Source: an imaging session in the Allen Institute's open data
# A picture that builds and a newness that fades: nine VIP cells in their first hour with new images

Most responses in visual cortex shrink when a stimulus is repeated. The nine inhibitory cells in this recording did the opposite for one picture out of eight. Its first flash was unremarkable. As it kept flashing, their calcium climbed for four to six seconds, to roughly three times the level that the other pictures sustained. Activity rose on all 14 occasions that the picture came round.

The mouse had never seen any of these pictures before, and a second, slower process ran underneath. Six cells lost about three quarters of their response to a flash within twenty minutes, much of it between each picture's first appearance and its second. Two of the other three increasingly became active when a flash was left out, a habit usually linked to familiar images. So in this patch of cortex the cells that most clearly took on that habit were not the ones that lost their response.

## The circuit and the experiment

VIP cells are inhibitory neurons named after a peptide they make, vasoactive intestinal peptide. Other work has shown that a main target of theirs is another inhibitory class, the somatostatin cells, which restrain the excitatory pyramidal cells. Active VIP cells can therefore release a brake on the local circuit. Somatostatin cells inhibit VIP cells in return, so the two classes compete. VIP cells also receive acetylcholine from the basal forebrain, which links them to locomotion and arousal (Fu and colleagues, 2015).

The cells described here lay 175 micrometres deep in the primary visual cortex of a six-month-old male mouse. They carried the calcium indicator GCaMP6f and were imaged 31 times a second. Only VIP cells were recorded, so every statement about their partners is inference.

The head-fixed mouse stood on a wheel. A natural picture flashed for a quarter of a second every three quarters of a second, with grey in between. After a run of flashes lasting a median of 23 seconds the picture changed, and a prompt lick earned water. The mouse had learned this task on a different set of pictures. The hour contained 110 changes and 169 omitted flashes. Five minutes of grey screen came before and after it, and a film ended the session.

Two measures recur below, both in percent of a cell's resting fluorescence. "Activity" is the level above rest. The "flash response" is the quick rise caused by a single flash. Resting fluorescence includes a large background, so ratios mean more than absolute sizes. Values are averages of the nine cells unless stated.

## Every cell answered the pictures, and had preferences

All nine cells were driven by the flashes, as expected of VIP cells facing new images (Garrett and colleagues, 2020). Their calcium began to rise about 0.1 seconds after a picture appeared and peaked at 0.3 seconds. The first flash of a changed picture gave a response of 6.5%, against 2.7% for the flash before it, and every cell at least doubled its response.

The cells also distinguished the pictures. The average flash response ranged from 1.1% for the weakest picture to 5.1% for the strongest. Each cell's preferences held from one half of the hour to the other, with correlations of 0.62 to 0.97. The pattern across just nine cells identified the picture in 55% of held-out runs of flashes, where chance is 12.5%. These preferences are probably inherited from the excitatory cells that supply each VIP cell.

## One picture set off a slow surge

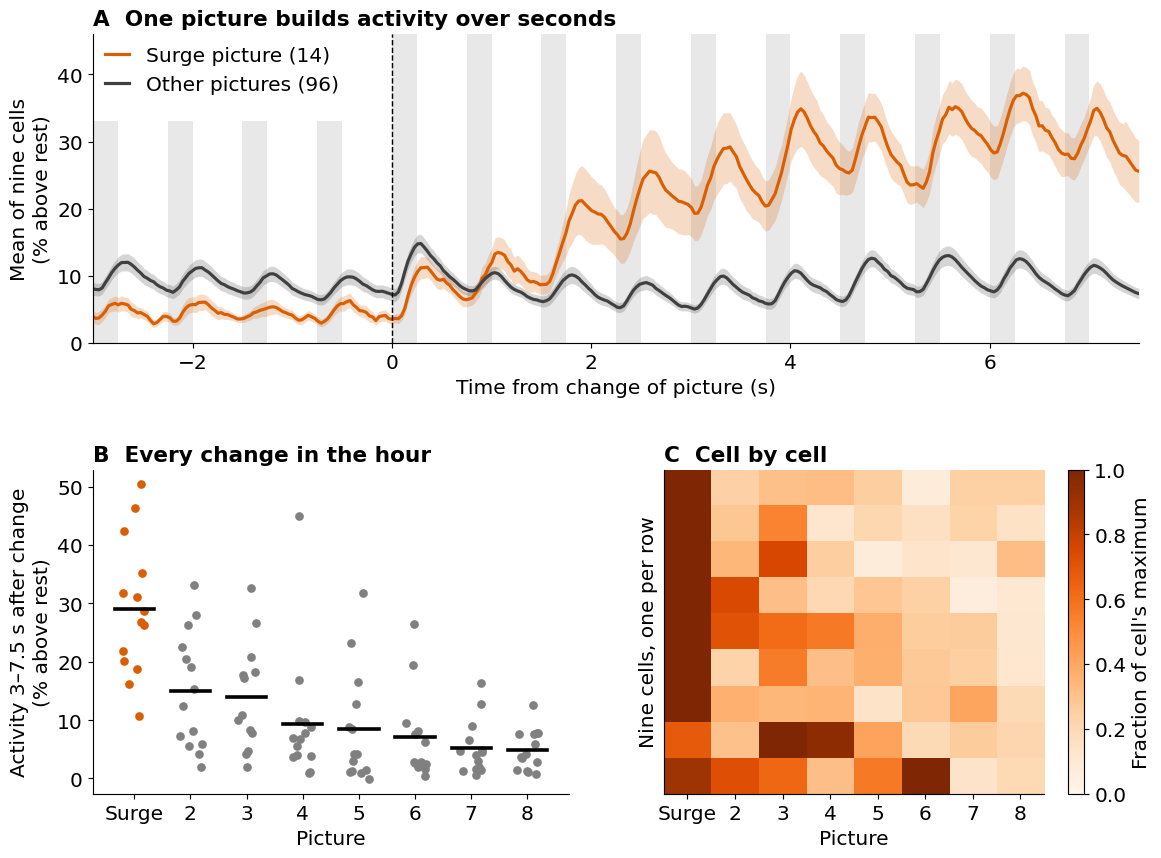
*Grey bars mark flashes, and shading is the standard error. In B each dot is one change of picture.*

One picture, which I will call the surge picture, drew an ordinary first response: 6.7%, against 6.5% for the others. Between 3 and 7.5 seconds after the change, however, activity averaged 29%, against 9% for the other seven and 15% for the runner-up. Without the brightest cell, the contrast was still 21% against 7%. None of 10,000 shuffles of the picture labels produced so large a rise for any picture. Seven of the nine cells reached their highest level with this picture.

The surge was long-lived. It still averaged 24% over flashes 11 to 20, and had sunk to 13% in runs that went beyond flash 30. When another picture took over, activity halved in about two seconds. The surge did not wear out over the hour, averaging 27% on its first seven occasions and 32% on its last seven.

What set this picture apart was the level between flashes. Once a run was under way, two other pictures produced flash responses just as large, 7.5% and 8.0% against 8.0%. But just before each flash they left the cells at 10% and 12%, whereas the surge picture left them at 25%. Calcium piling up from equal pulses would not produce that difference. The cells probably kept firing through the grey intervals, although slower clearance of calcium at high levels could contribute.

The surge was not simply a bout of arousal. Pupil size, wheel speed, gaze and displacement of the brain were similar to those after other changes. With the wheel still, the surge picture held the cells at 20% and the others at 5%. The surrounding tissue reached only 2%. Drinking did seem to delay the surge. On eight rewarded occasions it typically reached half height after 4.8 seconds and peaked at six. On six unrewarded occasions it reached half height after 2.0 seconds and peaked at four.

Other work offers a likely mechanism. During a prolonged grating, VIP cells grow more active over seconds while most somatostatin cells grow less active (Heintz and colleagues, 2022). VIP cells also favour weak, low-contrast stimuli, and somatostatin cells strong ones (Millman and colleagues, 2020). My guess is that this picture excited the local VIP cells while recruiting few of their rivals, so that each flash tipped the competition further. The pictures themselves were not available, so the feature responsible is unknown.

## Six cells lost most of their response within minutes

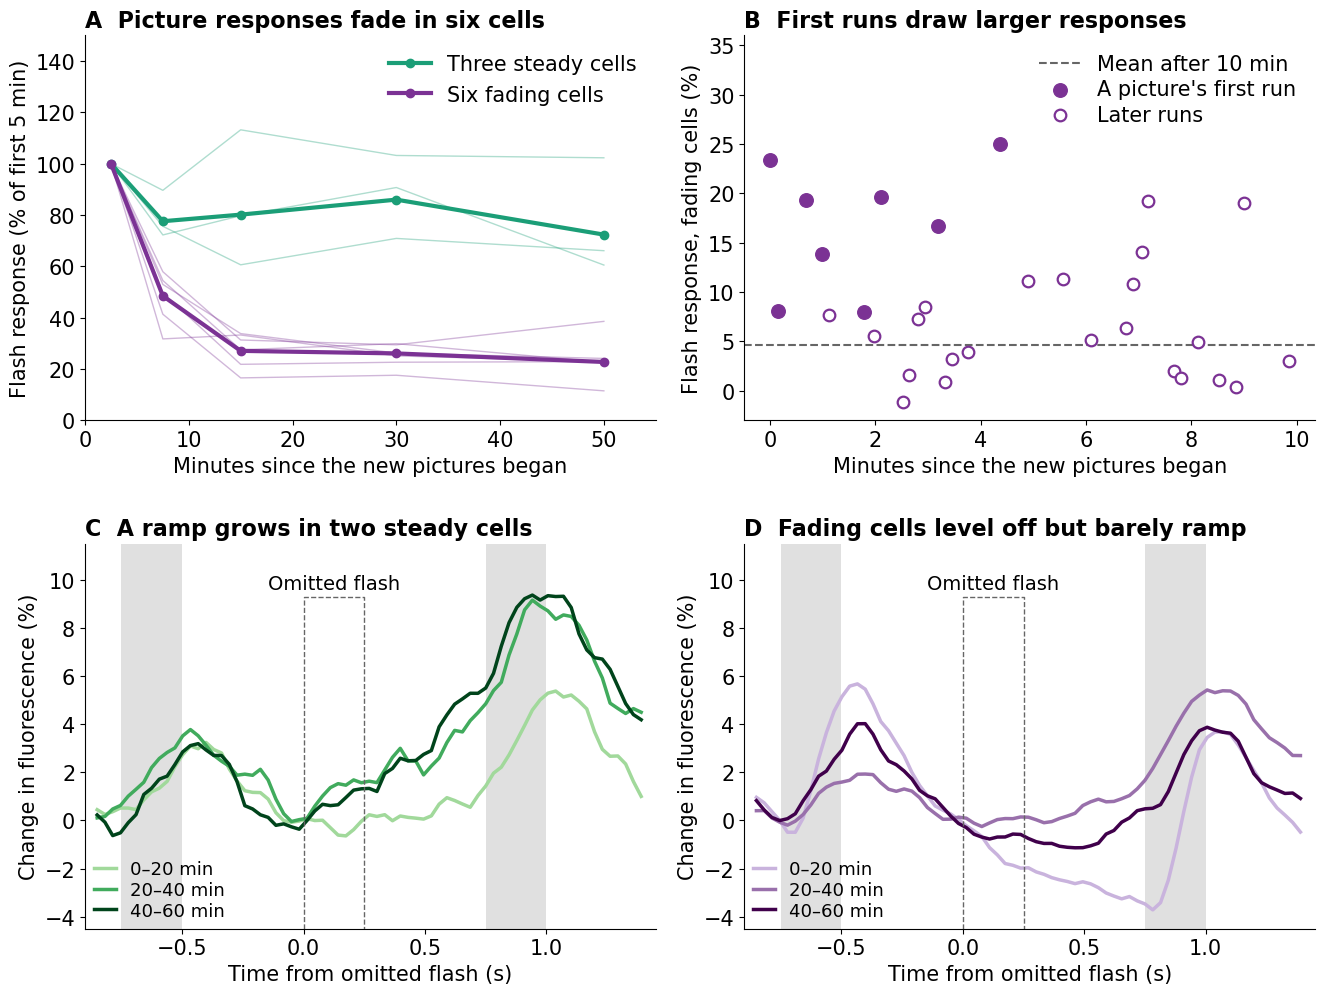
*In A, thin lines are single cells and all eight pictures count equally. In B, each dot averages the first eight flashes of a run. In C and D, grey bars mark real flashes.*

Six "fading" cells had an average flash response of 9.7% in the first five minutes. It was 4.7% in the next five, 2.7% between minutes 10 and 20, and 2.2% in the last twenty minutes. The other three, the "steady" cells, went only from 3.1% to 2.3%, and none declined reliably.

Much of the loss came in one step, separately for each picture. Over the first eight flashes of a run, the fading cells gave 17% on a picture's first appearance, 7% on its second and 5% after the first ten minutes. All eight pictures dropped at the second appearance. The start of the task cannot explain this, because first and repeated appearances were interleaved. The last picture to arrive, after more than four minutes, drew 25%, as much as the very first, while pictures already shown were drawing far less. Nor did rest restore the response: pictures returning after more than five minutes away drew only 6%.

Drowsiness does not explain the fading. The pupil widened by about 18% between the first ten minutes and the last half hour, the mouse moved slightly more, and the fading remained among flashes seen while standing still. Slow dimming of the cells explains only a part. Between those same periods the six kept 22–47% of their response, or 29–64% after allowing for changes in brightness. One steady cell dimmed as much as the fading cells and kept its response.

The two groups also fluctuated somewhat separately during the task. Correlations averaged 0.67 among steady cells, 0.57 among fading cells and 0.40 between groups. They should not be taken for established cell types. The separation nearly vanished during the film, and one steady cell, which brightened over the hour, would count as half faded if that brightening were discounted.

Because a new picture could still drive them fully, the cells had not simply tired. The probable cause is a rapid weakening of the particular inputs that carry each picture, or a strengthening of the inhibition that it recruits. If so, a new picture releases the cortical brake most strongly on its first run, typically about 14 seconds long, and an hour's average hides this.

## Two steady cells began to fill the gaps

With familiar pictures, VIP cells are known to ramp up when a flash is omitted. With new pictures they show little such activity (Garrett and colleagues, 2020). Seven cells here followed that rule and, on average, stayed flat or decayed during an omission.

Two of the steady cells did ramp, and increasingly so. Their rise by the end of the gap was about 1% in the first twenty minutes, 4% in the second and 5% in the third (p < 0.001 for the trend). The ramp survived allowance for changes in brightness and appeared in gaps without licking. By the end of the hour, a missing picture raised these two cells more than an average real one. They still responded to real flashes, so they had taken on only part of the familiar pattern. The fading cells shifted in the same direction, from a 3% fall during early gaps to roughly no change later, partly because they had less calcium left to lose.

The ramp need not be a signal of surprise. The two ramping cells gained the most from the long grey screen after the task, reaching five times their task average, or two and a half times at matched running speeds. Electrical recordings in this task have found that visual cortical firing ramps straight through an omission, with no distinct response to it (Nitzan and Buzsáki, 2025). The simplest reading is that, by late in the session, these cells climbed whenever the screen stayed blank. Their growing ramp could reflect familiarity, but arousal rose over the same hour. After allowing for pupil size and movement, the growth remained reliable in only one of the two.

## A few slow steps made a large difference

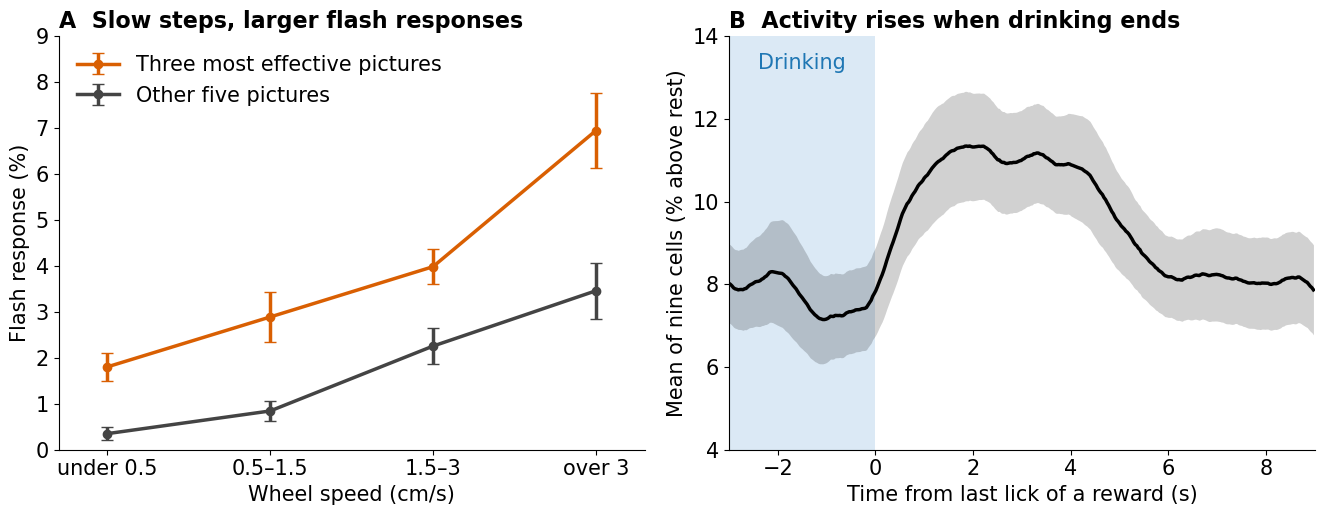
*Panel A shows repeated flashes without licking, after the first ten minutes. Panel B averages 72 drinking bouts, leaving out those with the surge picture. Bars and shading are standard errors.*

This mouse hardly ran during the task. The wheel turned at less than 5 centimetres per second for 91% of the hour. Yet the cells were very sensitive to these small movements. The flash response was 0.7% with the wheel still, had already doubled at about 1 centimetre per second, and reached 4.5% above 3 centimetres per second. All nine cells showed the effect. Once the early newness had passed, the five weaker pictures barely moved the cells of a stationary mouse, at 0.3%.

The quick rise needed a picture: omitted flashes brought none at any speed. But the level between flashes also rose, from 4% when still to 10% at the higher speeds. Sideways shifts of the brain accounted for only a few percent of the variation in flash responses. Pupil size added little once speed and picture were allowed for.

A plausible mechanism is that movement-related input, perhaps acetylcholine, brings VIP cells close to threshold, so that a weak visual input can make them fire. The recording does not show that movement multiplies the visual input, because simple addition of picture and behavioural state predicted held-out responses equally well.

## The cells rose after a reward was finished

Reward is known to activate VIP cells across the cortex, with slower responses in visual cortex than elsewhere (Szadai and colleagues, 2022). Here the rise waited for the drinking to end. Activity was 7.7% before a rewarded change and 7.9% in the middle of drinking, even though the pupil had by then widened by 9%.

Drinking lasted about three seconds. Around the last lick the cells began to climb. Leaving aside the surge picture, they went from 7.5% in the two seconds before it to 11% one to four seconds after. All nine cells rose, and their average rose after 85% of the 72 bouts. The rise came later after longer drinks and was absent after unrewarded changes. The mouse often started stepping at that moment, but the rise was as large in the half of the bouts followed by the least movement.

Only one cell clearly fell below its earlier level during drinking, from 11.6% to 7.4%, and it tended to dip after unrewarded changes too. One guess is that reward supplies a slow excitation that is held in check while the mouse consumes it. Another is that the cells follow arousal or the return of attention to the screen, since the pupil stayed wide after drinking. Licking also displaces the brain, so the level during drinking is less certain than the rise afterwards.

## The cells did not foretell a lick

The mouse relied heavily on guessing. It made 705 unrewarded bouts of licking, typically 4.3 seconds apart, and cut short 690 of its 815 trials by licking early. It did see the changes. After a pause of at least three seconds, it licked within three quarters of a second of 77% of changed pictures and 45% of repeated ones.

The VIP cells gave no useful warning of these guesses. Their response was 1.7% to repeated flashes that were followed by a lick and 1.9% to those that were not. On held-out flashes, the nine cells together predicted a lick with a score of 0.52, where 0.5 is chance and 1 is perfect. Time since the previous lick scored 0.61.

Nor did responses differ reliably between the 77 changes the mouse caught and the 28 it missed, at 6.1% and 7.4%. That is a weak test, because 23 of the misses were merely late licks, arriving within 1.2 seconds. The urge to lick probably arose elsewhere, with these cells reflecting the conditions for seeing more than the decision.

## Two cells led separate lives

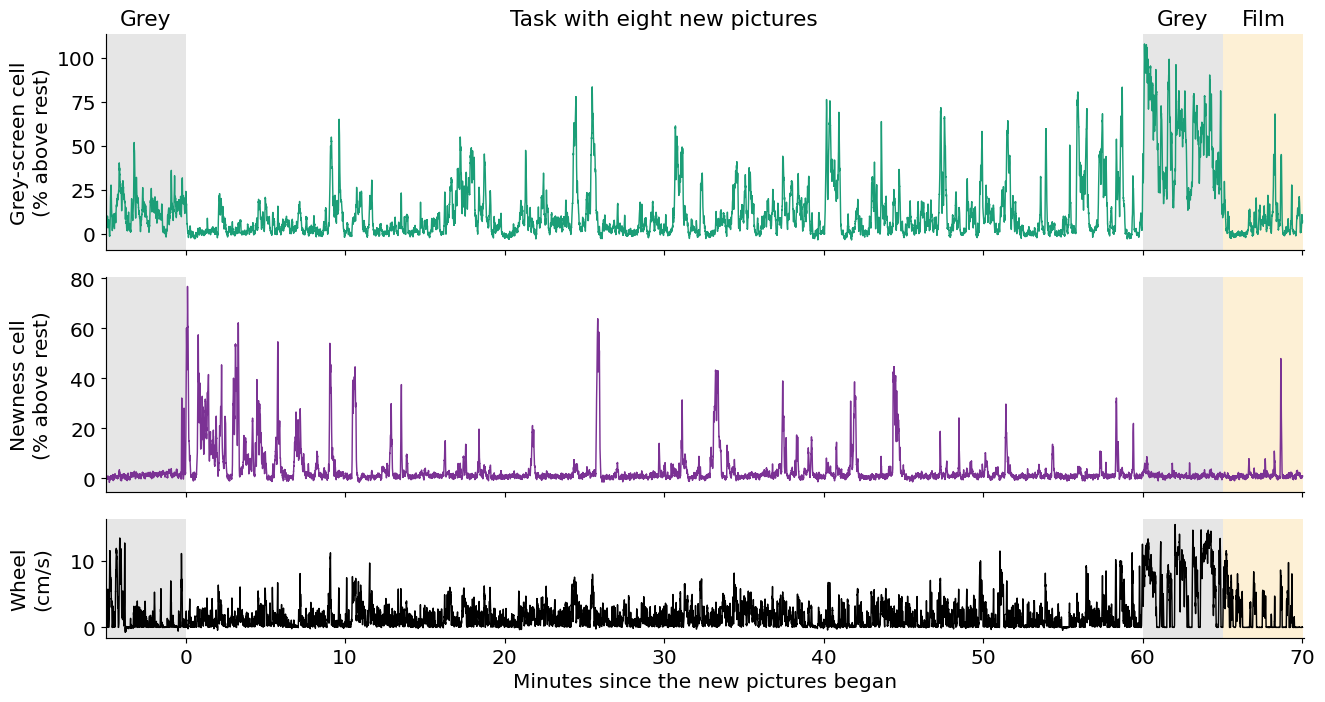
*The two most dissimilar cells through the whole session, with wheel speed below.*

The cells mostly rose and fell together, with an average correlation of about 0.5 during the task. One pair was nearly independent, at 0.05.

The "grey-screen cell" was one of the two that ramped, and the one that fell during drinking. The arrival of the new pictures lowered its activity from 14% on the opening grey screen to 4% in the first five minutes, although each flash still gave it a small lift. On the closing grey screen, when the mouse finally ran in earnest, it averaged 54%. The film then shut it down. At comparable running speeds it stood at 62% on grey and 9% during the film. At those speeds the nine-cell average fell too, from 19% to 9%.

The "newness cell" was the steepest of the fading cells. It jumped from under 2% on the opening grey screen to 15% in the first five minutes of pictures. It then narrowed its interests, responding about three times as strongly to one favourite as to any other picture. That favourite was not the surge picture. On the closing grey screen it stayed near 1% even during running, which defies the usual description of a VIP cell. It was still healthy enough to produce a large burst during the film.

My guess is that the two cells receive different mixtures of the same inputs. The first would have strong steady excitation tied to behavioural state, opposed by visually driven inhibition. The second would depend mainly on visual excitation, though not wholly: it burst twice on grey in the last 15 seconds before the first picture.

## What this hour suggests

In this mouse, VIP activity depended on which picture was showing, how many seconds it had been repeating, whether it had been seen before, and whether the animal was stepping or had just finished drinking. If these cells release pyramidal cells from inhibition, as other work indicates, that release was strong and broad when each picture first appeared. Afterwards it came in episodes, tied to particular pictures and to movement. Nine cells in one animal cannot show how common this arrangement is. The clearest prediction is that nearby somatostatin cells should fall quiet over the same few seconds in which the surge builds.

